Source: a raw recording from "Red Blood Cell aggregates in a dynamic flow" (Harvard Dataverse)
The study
The authors developed automatic detection of red blood cell aggregates in microchannel flow. Human red cells in their own plasma are entrained and sheared by a second fluid stream. The collection covers two samples (#6 at 23 °C, #11 at 37 °C), three hematocrits (5, 10, 15%) and five flow rates (5 to 35 µL/hr), one recording each.

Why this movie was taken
It is the sample #6, 23 °C, 15% hematocrit, 5 µL/hr condition (listed shear rate 4.0/s). Transmitted light, 20X, unstained, cropped to the blood layer (entraining fluid above, wall below; inferred). Flow is right to left (inferred). The tint is the authors' detection, coding object size in each frame: blue small, green medium, red large (order inferred, limits unknown). It is not a stain or an identity; touching or overlapping cells may be tinted as one object, so a colour change need not mean binding or break-up. Black circles appear to mark centroids. 60 frames, 0.125 s apart, 0 to 7.4 s, subsampled from 160 frames/s; about 0.54 µm/pixel (inferred). No untinted version exists. Time since flow onset is unknown; no stimulus is recorded. Motionless specks are probably dirt.

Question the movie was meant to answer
At this hematocrit and flow rate, how are the cells grouped as they pass, what sizes are detected, and does this change over the recording?

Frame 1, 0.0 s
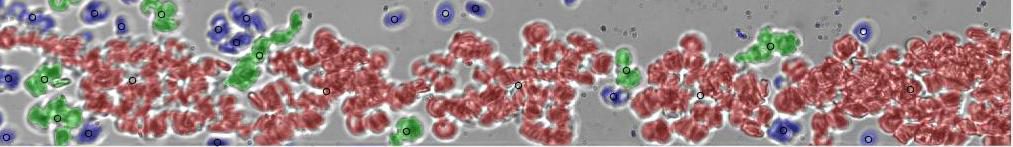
Human red cells in their own plasma are being carried through a microchannel, dragged along by a second stream. Each cell is a flexible, biconcave disc about 8 µm across. From other work, plasma proteins, chiefly fibrinogen, make such discs attract weakly, either by bridging neighbouring membranes or by being depleted from the gap between them. The discs then stack into rouleaux, which join into branched networks. The bonds are reversible: shear pulls cells apart, while slow flow lets them meet and stay together. The recording asks where that balance lies at 15% hematocrit and a nominal 4 s⁻¹, a shear rate low enough for aggregates to be expected.

The blood already starts heavily grouped. Most cells belong to five objects in the large class, several spanning much of the layer's depth, with cell-poor plasma between some of them. Single cells and small groups lie mainly along the entraining-fluid side, near the wall and at the downstream end. The close-up shows overlapping cells around open plasma pockets, and this object's centroid falls beside one, so it is a loose network rather than a solid clump. Crowding could also make unbound cells touch or overlap, so one frame cannot prove adhesion; cells that keep their neighbours while travelling would support it.

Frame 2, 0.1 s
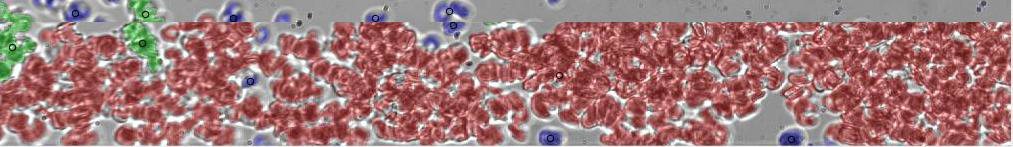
The blood's own grouping cannot be read at this moment, because most of this frame is spliced in from another moment of the recording. A straight seam crosses it just below its outer margin. Beneath the seam, the cell-covered area is about half as large again as at 0.0 s, nearly all of it detected as one large object. No process in the blood could pack cells so fast. Rouleaux usually take seconds to build, the listed shear gives only about half a unit of strain in 0.125 s, and outer cells drift only about 10 µm in that time. The single large object is therefore no evidence of aggregation, inflow or crowding at 0.1 s.

Only the narrow strip outside the seam continues from the first frame. There, single cells, with a few medium groups toward the downstream end, drift downstream at roughly 80-100 µm/s, too slowly to replace the layer's contents between frames. This fits the starting picture of unattached cells and small groups along the entraining-fluid side. Whether the five large objects kept their cells through this interval has to be judged from the frames on either side.

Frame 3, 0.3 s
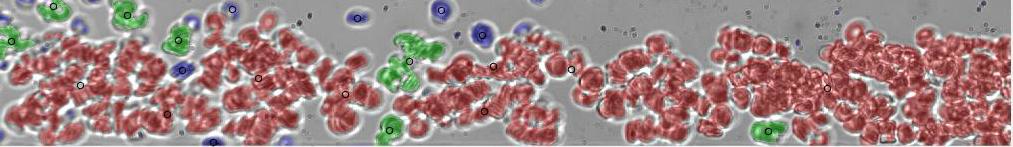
The blood is still in the loosely grouped state of the first frame, with roughly seven or eight large objects against five at 0.0 s and more medium and small ones toward the entraining fluid and downstream. The crowd beneath the seam at 0.1 s has no counterpart here and no effect on what follows, so nothing merged and then broke up. Many large neighbours are separated only by thin plasma gaps, so small changes in spacing can split or join objects without any bond breaking; the higher count is within what such gaps could produce.

Some features can be followed from the first frame. A medium group at the wall creeps about 9 µm downstream, roughly 35 µm/s, while single cells in the outer fluid drift at about 80-100 µm/s. Cells near the wall thus already lag those farther out, as expected in shear.

Upstream, the cells stay tightly overlapped, while plasma notches the layer's outer edge, showing uneven cell packing along the stream. In the close-up, a stationary speck now counts as small, so that class can include dirt.

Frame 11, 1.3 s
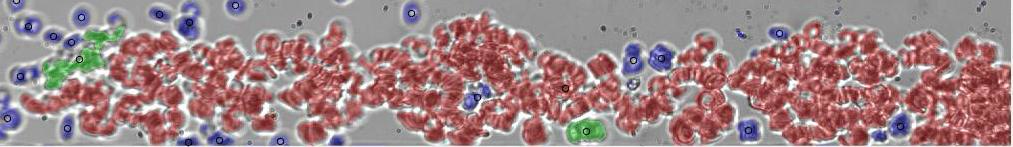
The flow is carrying and shearing one dense group that stays recognizable as it travels. Its packed cells, raised into a mound on the entraining-fluid side, move from the upstream half to mid-field at roughly 200-230 µm/s. They remain together for about a second, or about four units of nominal strain. This favours adhesion, though dense neighbours carried at similar speeds could also stay together.

Cells beneath the mound move only about a third as fast, as expected near a stationary wall. The group therefore changes outline as its layers slide, behaving like a deformable network; probably some contacts hold while others slip or re-form. The flow as a whole is also quickening: typical speeds rise about one and a half times since the start, from roughly 85 to 130 µm/s in the outer part and from 40 to 60 µm/s at the wall. Drive and shear are therefore not constant, even with a fixed pump setting.

Nearly all the crowded cells now count as one large object, but passing plasma gaps split and rejoined it along the way. Single cells are more numerous downstream, toward the entraining fluid. I cannot trace them to any group, so they may have arrived unattached or been sheared off.

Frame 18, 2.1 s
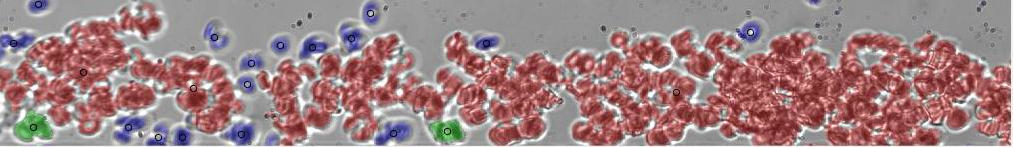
The flow now separates the mounded group from the cells behind it, giving the recording its clearest candidate for shear-driven splitting. The two were contiguous at first; a notch between them deepened into a plasma gap by 1.8 s, and the gap then travelled downstream with them. The mound, reaching into faster fluid, moves at about 200 µm/s against roughly 150 µm/s for its followers, so it probably pulled ahead. Whether adhesive contacts broke, or unbound neighbours simply parted, cannot be resolved. The mound stays together while its outline flattens along the flow.

Upstream, a still denser clump, its cells too overlapped to distinguish, has entered and crosses intact. Behind it, a short stack of parallel discs seen edge-on strengthens the case for rouleaux.

Some single cells beside the mound creep at only about 20 µm/s, probably near the channel floor or roof. Faster groups can pass over or under them, so cells at different depths may be counted as one object.

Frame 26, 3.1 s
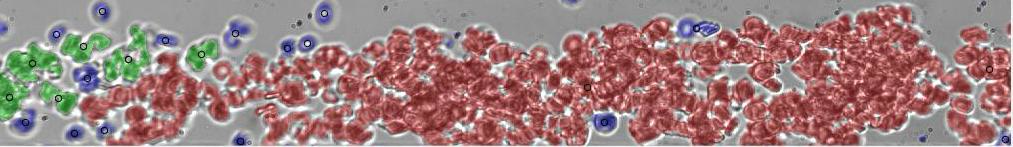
The densest clump stays together as it crosses to the downstream half at roughly 200 µm/s. About a second of visible cohesion, some four units of nominal strain, favours adhesion as it did for the mound, although its cells overlap too much to follow individual contacts.

The clump also closes on slower cells ahead: the plasma gap in front of it, clear at 2.6 s, has filled by 3.1 s, and the two now count as one object. Shear can thus bring groups together as well as separate them, but some cells may simply pass at different depths, so joining does not prove bonding. Behind, another packed mass enters, reaching further into the entraining fluid, while looser groups at the downstream end now count mostly as medium and small.

The sudden mismatched crowd at 2.5 s, beneath a straight seam, is a splice from another moment, like the one at 0.1 s. Only the strip outside the seam fits its neighbours, so that single large object is not an event in the blood.

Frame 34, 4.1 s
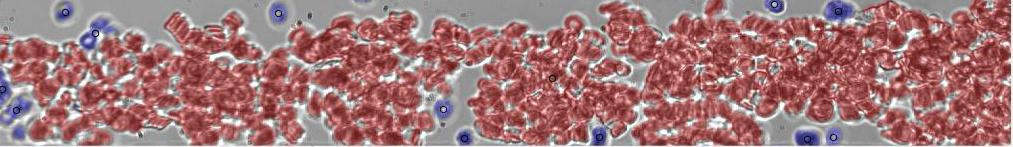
The shear is now tipping a rouleau over without taking it apart, the best evidence yet that the cells adhere. On the entraining-fluid side, a short stack of discs seen edge-on rides a larger group at about 250 µm/s. It stands upright at 3.8 s, then leans progressively downstream by 4.1 s, as expected when its outer end lies in faster fluid. The discs keep their order through the turn, which chance overlap would hardly produce. The stack probably rotates about its attachment to the group, although that bond itself is not resolved.

Below, the packed mass crosses toward mid-field and the layer closes up: the medium groups at the downstream end have left or joined larger ones, and nearly all crowded cells count as one large object. A plasma gap still rises from the wall, bridged on its outer side by a few cells, so this object may hang on slender contacts or overlaps. Isolated cells near the wall still creep at about 20 µm/s, and groups outrun them.

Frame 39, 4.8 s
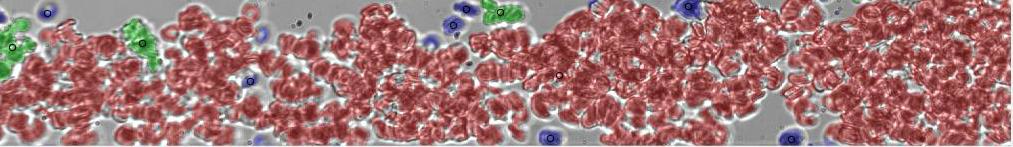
The blood layer is becoming more tightly packed as the dense mass crosses to mid-field and a deeper one follows, so nearly all its cells still count as one large object. Near the wall, the mass catches up with the cells ahead: the plasma gap between them narrows steadily until 4.5 s and is gone by 4.8 s. That brings cells close enough to bind, though touch or overlap would look the same. A brief count of two large objects at 4.4 s reflects thin gaps rather than break-up.

Along the entraining-fluid side, a short edge-on stack of discs moves at about 210 µm/s and is detected alternately as separate and as part of the large object, so its attachment is uncertain. Beside it, the earlier rouleau keeps lowering downstream. Farther upstream, a touching pair draws apart by 4.5 s, possibly through shear.

The sudden loosening at 4.6 s is a misplaced frame, not a dispersal. Its groups fit between those at 0.0 and 0.3 s, and its outer strip is the one seen above the seam at 0.1 s; the slow cells at the wall vanish for that frame and then return almost where they were.

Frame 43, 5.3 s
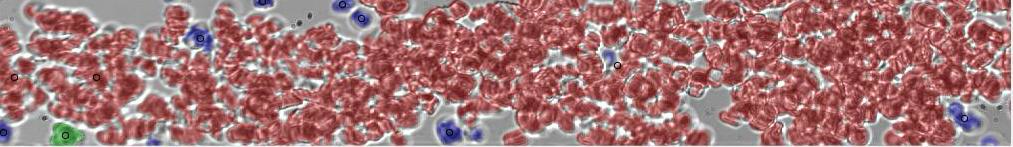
The plasma gap separating the dense mass from the deeper one behind is narrowing from the entraining-fluid side toward the wall. The outer cells travel faster: the channel between the masses is reduced to thin seams by 5.1 s, too fine to keep the two from counting together, while its wall end survives as a pocket moving at only about 60 µm/s. A small edge-on stack crosses the gap by 5.0 s and is then lost among the cells ahead. Near the wall, two creeping single cells are overtaken and counted with the large object; this could be capture, or simply overlap at another depth.

Beyond the layer, two neighbouring single cells about 8 µm apart across the flow swap order. The outer gains roughly 17 µm in 0.5 s, close to the listed 4 s⁻¹. Yet another single at similar height travels nearly twice as fast, so channel depth also sets speed.

Most cells still form one large object; downstream pieces now count separately, without a visible rupture.

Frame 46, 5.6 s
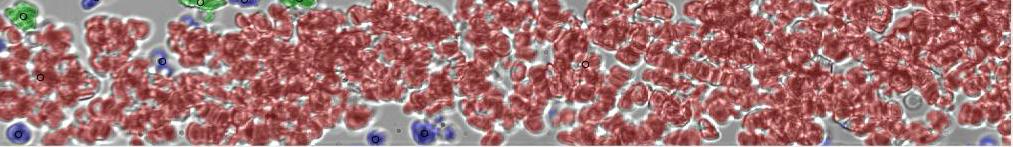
The flow leaves wall-hugging cells behind as denser groups slide past, so overlap or brief contact there does not amount to capture. One creeping cell emerges from the trailing edge of the large mass by 5.4 s and stays free as that edge draws away: the mass advances at roughly 65 µm/s near the wall, the singles at about 35 µm/s. This favours the pass-by explanation for the cells overtaken earlier, although those individuals were not followed.

A thin plasma seam between the two dense masses splits them into two large objects at 5.4 s. They count as one again by 5.5 s, through contact or overlap.

In the deeper mass, a row of narrow parallel discs, probably a rouleau lying along the flow, holds its order over the last two frames. At the outer edge, a small knob of cells moving at about 220 µm/s becomes a separate medium object by 5.6 s, possibly sheared off by the faster fluid.

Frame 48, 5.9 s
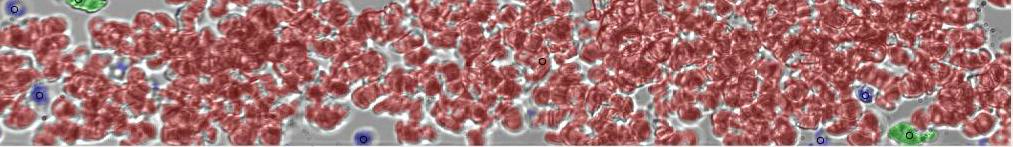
The shear is folding the following mass over the wall pocket. Its outer shoulder advances downstream at about 105 µm/s, while the mass ahead trails off near the wall at about 50 µm/s and a single cell at the wall creeps at about 25 µm/s. The pocket therefore shortens and is roofed over, as faster outer layers reach across slower ones. Typical cell speeds rise by about 2 s⁻¹ across the layer. Only a comparison of the slowest wall cell with the fastest outer groups, at about 230-260 µm/s, gives 3 s⁻¹, so the cells here experience less shear than the listed 4 s⁻¹.

Another creeping cell, separate at 5.8 s, is reached by the advancing front and counted with it by 5.9 s. Given the earlier pass-by, this encounter may not last.

Most cells still form one large object. Two downstream pieces counted separately at 5.8 s rejoin at once, so their thin gaps show no lasting break-up. On the outer side, one medium group travels ahead still separate, consistent with detachment or independent arrival. Plasma now enters at the upstream outer corner, so packing may loosen next.

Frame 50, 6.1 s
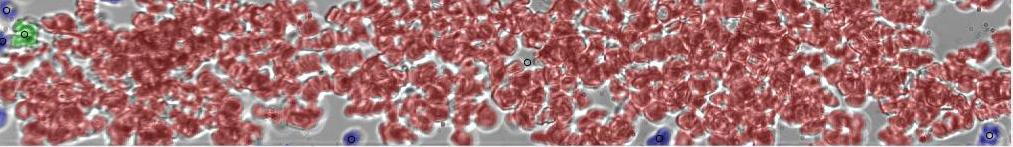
The shear has now completed the fold over the wall pocket. The following mass's outer shoulder, at roughly 105 µm/s, reaches the trailing cells of the mass ahead, which move at about 60 µm/s. By 6.1 s a continuous roof of cells covers plasma in which a single cell still creeps at about 25 µm/s. Layers sliding at different speeds thus make new contacts, though adhesion across this one is untested.

At the downstream end, the leading tip of an outer row runs ahead at about 170 µm/s and becomes a separate medium object by 6.1 s, possibly pulled off by faster fluid. A cluster near the wall counts as medium at 6.0 s and large again at 6.1 s while barely moving, so that change is only a thin gap.

The close-up's apparent loosening is mainly passage: the dense clump leaves and looser cells with plasma slits follow. The upstream plasma gap enlarges as its downstream border advances, but most cells still form one large object.

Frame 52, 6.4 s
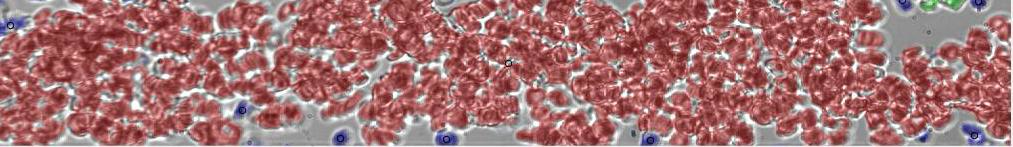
The flow is again stranding slow wall cells as the layer above moves on, so being counted with the large object does not mean they are bound to it. One cell beneath the following mass, counted with it at 6.1 and 6.3 s, is separate by 6.4 s, having crept at only about 30 µm/s. Farther upstream, another is absorbed at 6.3 s and free again by 6.4 s. Such brief contacts suggest weak adhesion, or mere overlap at different depths.

The fold over the wall pocket persists but is being stretched. Its outer shoulder advances at roughly 130 µm/s against about 70 µm/s for cells beneath, and an oblique plasma seam opens between them, so shear is probably separating the layers. The large object nevertheless remains continuous elsewhere.

Upstream, a short edge-on stack projects into the plasma gap and moves at about 100 µm/s, still with the mass ahead. At the outer edge, singles and medium pieces follow, so looser packing is arriving there.

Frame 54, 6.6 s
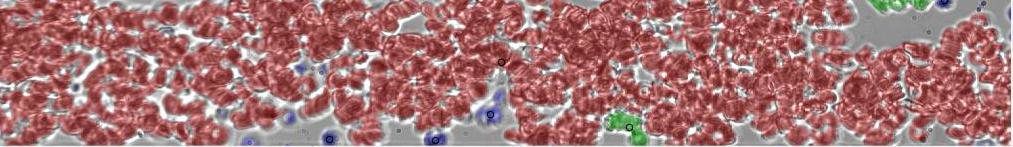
The shear is separating the two masses along their wall side while their outer layers stay joined, as expected if the fold was held mainly by crowding or weak contacts. The trailing edge of the mass ahead draws away at roughly 85 µm/s, and the seam opens into a plasma notch reaching up from the wall pocket. A cell at that edge, creeping at about 40 µm/s, is left in the notch and counts separately by 6.6 s.

The flow is meanwhile slowing. Mid-layer speeds fall from about 105 µm/s at 6.1 s to about 60 µm/s by 6.6 s, and wall cells slow as well, so shear across the layer weakens as the masses part.

A wall cell moving at about 20-25 µm/s counts as single, then large, then as part of a medium group, showing how passing neighbours change its detected size.

Upstream, the short edge-on stack keeps its shape at about 80-85 µm/s, although it counts as medium for one frame. The mass behind closes beneath it; the two count as separate large objects at 6.5 s and as one at 6.6 s, without proving adhesion. Outer cells there move at only about 70 µm/s, partly because the flow is slowing and perhaps also because they lie near the channel floor or roof.

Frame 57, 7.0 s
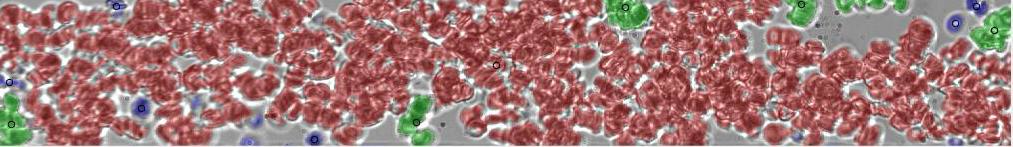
The whole flow keeps slowing, yet shear still unravels the trailing edge of the mass ahead. At the upstream plasma gap, the short edge-on stack keeps its shape while its speed falls from about 75 to 55 µm/s, and a wall cell farther downstream slows from about 25 to 17 µm/s. A similar fractional drop at both heights, if the frames are evenly spaced, points to weaker drive rather than local jamming; uneven pump delivery is one possible cause.

Beside the plasma notch, a few trailing cells have parted from the mass and count as a medium object by 7.0 s, together with a wall cell. That cell creeps at only about 20 µm/s while the others seem to move several times faster, so this group is probably a passing contact or overlap. The cell left in the notch is reached by the following mass at 6.9 s and counted with it.

The close-up shows the same sliding: one slightly blurred cell drifts at about 40 µm/s while its faster neighbours are replaced, and it counts as single only by 7.0 s. It probably lies at another depth.

The stack counts as small at 6.8 s and large afterward. Slow singles and medium groups follow along the outer edge, supporting looser inflow, but most cells remain in one large object.

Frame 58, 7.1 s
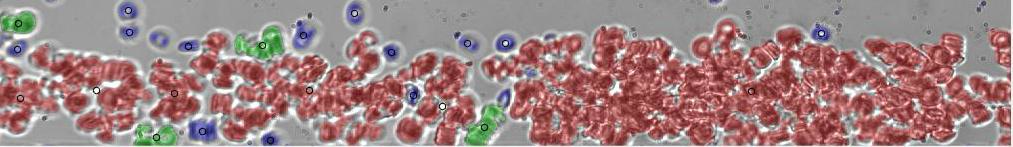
The blood layer has not thinned or broken up here: this is a misplaced frame whose cells belong near 2.5 s. Its outer strip is the one seen above the seam at that time, and its groups fit between those at 2.4 and 2.6 s. Nothing physical could produce the change either. The outer margin drops along almost the whole field in 0.125 s, when cells were moving at most a few tens of micrometres per frame, and even the creeping wall cells, which should have moved only 2-3 µm, have no counterparts where they were. The apparent break-up of the large object therefore says nothing about bonds at 7.1 s.

It does restore the earlier moment. The densest clump then filled the upstream half as one packed mass, with a plasma gap ahead of it, while downstream several large objects were separated by plasma, with singles and medium groups at both margins. In the close-up, parallel edge-on discs form a stack about one cell diameter wide and roughly twice as long, probably a rouleau lying along the flow. Stacking thus appeared early in the recording, where packing was looser and crowding explains it less well.

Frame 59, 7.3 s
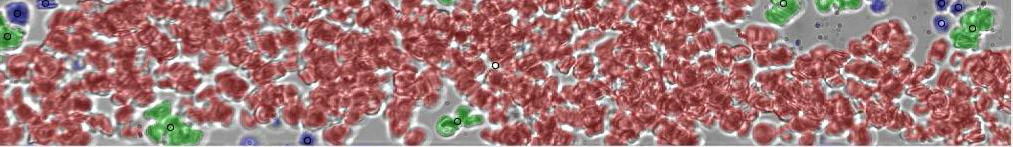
The layer is dense again, with nearly all its cells counted as one large object. The blood therefore did not break up and reassemble within a quarter of a second, and the loosened layer at 7.1 s was almost certainly a misplaced frame. Features described at 7.0 s are back: a plasma pocket at the wall containing a medium group, an upstream plasma gap on the entraining-fluid side, and slow singles and medium groups along that edge.

In the close-up, edge-on discs in parallel order border the upstream gap, probably the short stack followed earlier. If so, it has kept its form for nearly a second, favouring adhesion as in a rouleau. A plasma seam runs beneath this group, yet it still counts with the large object, so the detected object probably joins several cohesive groups through slender contacts or overlaps. Plasma still indents the upstream outer edge, but the layer as a whole has not shifted toward smaller groups.

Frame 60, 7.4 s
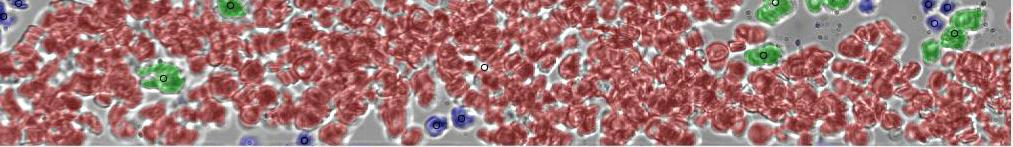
The flow has slowed to about half its pace of a second earlier, and the dense layer crosses with little rearrangement. A wall cell followed since 5.5 s has fallen from about 25 to 12 µm/s, and the edge-on stack at the upstream gap from about 85 to 45 µm/s since 6.4 s. Shear across the layer is now probably well below the listed 4 s⁻¹, a condition that should favour aggregation, although no added stacking is visible.

In the downstream half, the two-cell group in a plasma notch at the wall draws slightly apart and counts as two singles, both moving at about 40 µm/s, so any contact was weak, or was never adhesive. Farther downstream, the medium group in the wall pocket is absorbed into the large object, while another is outlined above it, so thin gaps rather than rupture explain these counts. At the upstream gap, a compact piece just beneath the stack becomes a separate medium object; the stack itself keeps its form and still counts as large.

The recording ends with nearly all cells in one large object. The detected size has risen since the start, when the largest object held only about a quarter of the cell area. Persistent stacks favour reversible aggregation, but crowding probably links several cohesive groups into that object, exaggerating true aggregate size.

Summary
Human red cells in plasma are carried and sheared by a neighbouring stream. Plasma proteins, chiefly fibrinogen, are known to stack them reversibly into rouleaux, and shear both gathers and separates these. Here, through most of the recording, outer groups moved at about 200-260 µm/s and wall cells at about 20-40 µm/s, so the layers slid past one another. A mounded group stayed together for about a second (to 1.3 s), then parted from its followers by 2.1 s. A denser clump also crossed intact by 3.1 s. At 3.8-4.1 s an edge-on stack tipped downstream with its discs in order. Deeper, denser masses then filled the layer. From 5.6 to 6.1 s one mass folded over a plasma pocket at the wall; by 6.6 s the two were parting along their wall side while still joined outside. Slow wall cells were overtaken and left behind. The flow was not steady: it quickened over the first second or so, and from about 6.3 s it slowed to roughly half by 7.4 s at all heights. The abrupt changes at 0.1, 2.5, 4.6 and 7.1 s are frames exchanged or spliced within the recording, not events in the blood.

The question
The movie answers this partly. Cells pass mostly in large, network-like groups, with small and medium objects confined mainly to the margins and plasma pockets. Detected size shifted upward. At 0.0 s there were five large objects, the largest holding about a quarter of the detected cell area. Through the first two seconds that share swung between about a quarter and nine-tenths as thin gaps opened and closed. From 4.5 s one object held about nine-tenths or more, to the end. The large class also grew from about 0.4 to 0.75 of the field by 5.6-6.3 s before easing slightly. Denser inflow explains the shift better than new bonding, and it came before the flow slowed. In the same group's study of such samples, average aggregate size rose sharply with hematocrit and was larger below 10 s⁻¹, less markedly at 15%; its authors note that aggregates overlapping at different depths can affect detected size [PMC6053157]. True aggregate size stays unresolved here, and 7.4 s of one unsteady recording cannot establish a steady state.

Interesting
1. An edge-on stack tipped without losing order (3.8-4.1 s), and another kept its form from 6.4 to 7.4 s. Rouleaux may turn as units, sparing their internal bonds. Confidence: moderate. Test: track stacks at higher magnification, with and without fibrinogen, at matched hematocrit.

2. Masses met and then parted along a seam (5.6-6.6 s) while each stayed largely coherent. Fresh contacts may be weaker than older ones, or only crowded. Confidence: low to moderate. Test: vary contact time before pulling pairs apart with optical tweezers, and repeat the flow in non-aggregating medium.

3. The flow halved in the last second at the wall and farther out alike. Pump delivery may have wavered, or denser, more viscous blood may have slowed the stream. Confidence: high for the slowing if frames are evenly spaced, low for its cause. Test: record pressure and tracer speed in both streams alongside local cell density.

4. Creeping cells were passed and freed (5.4, 6.4 s), and some singles at similar heights differed nearly twofold in speed. They may lie near the channel floor or roof, or drag on a surface. Confidence: high for the passing, moderate for depth. Test: image fluorescent cells confocally in flow, with coated and uncoated walls.

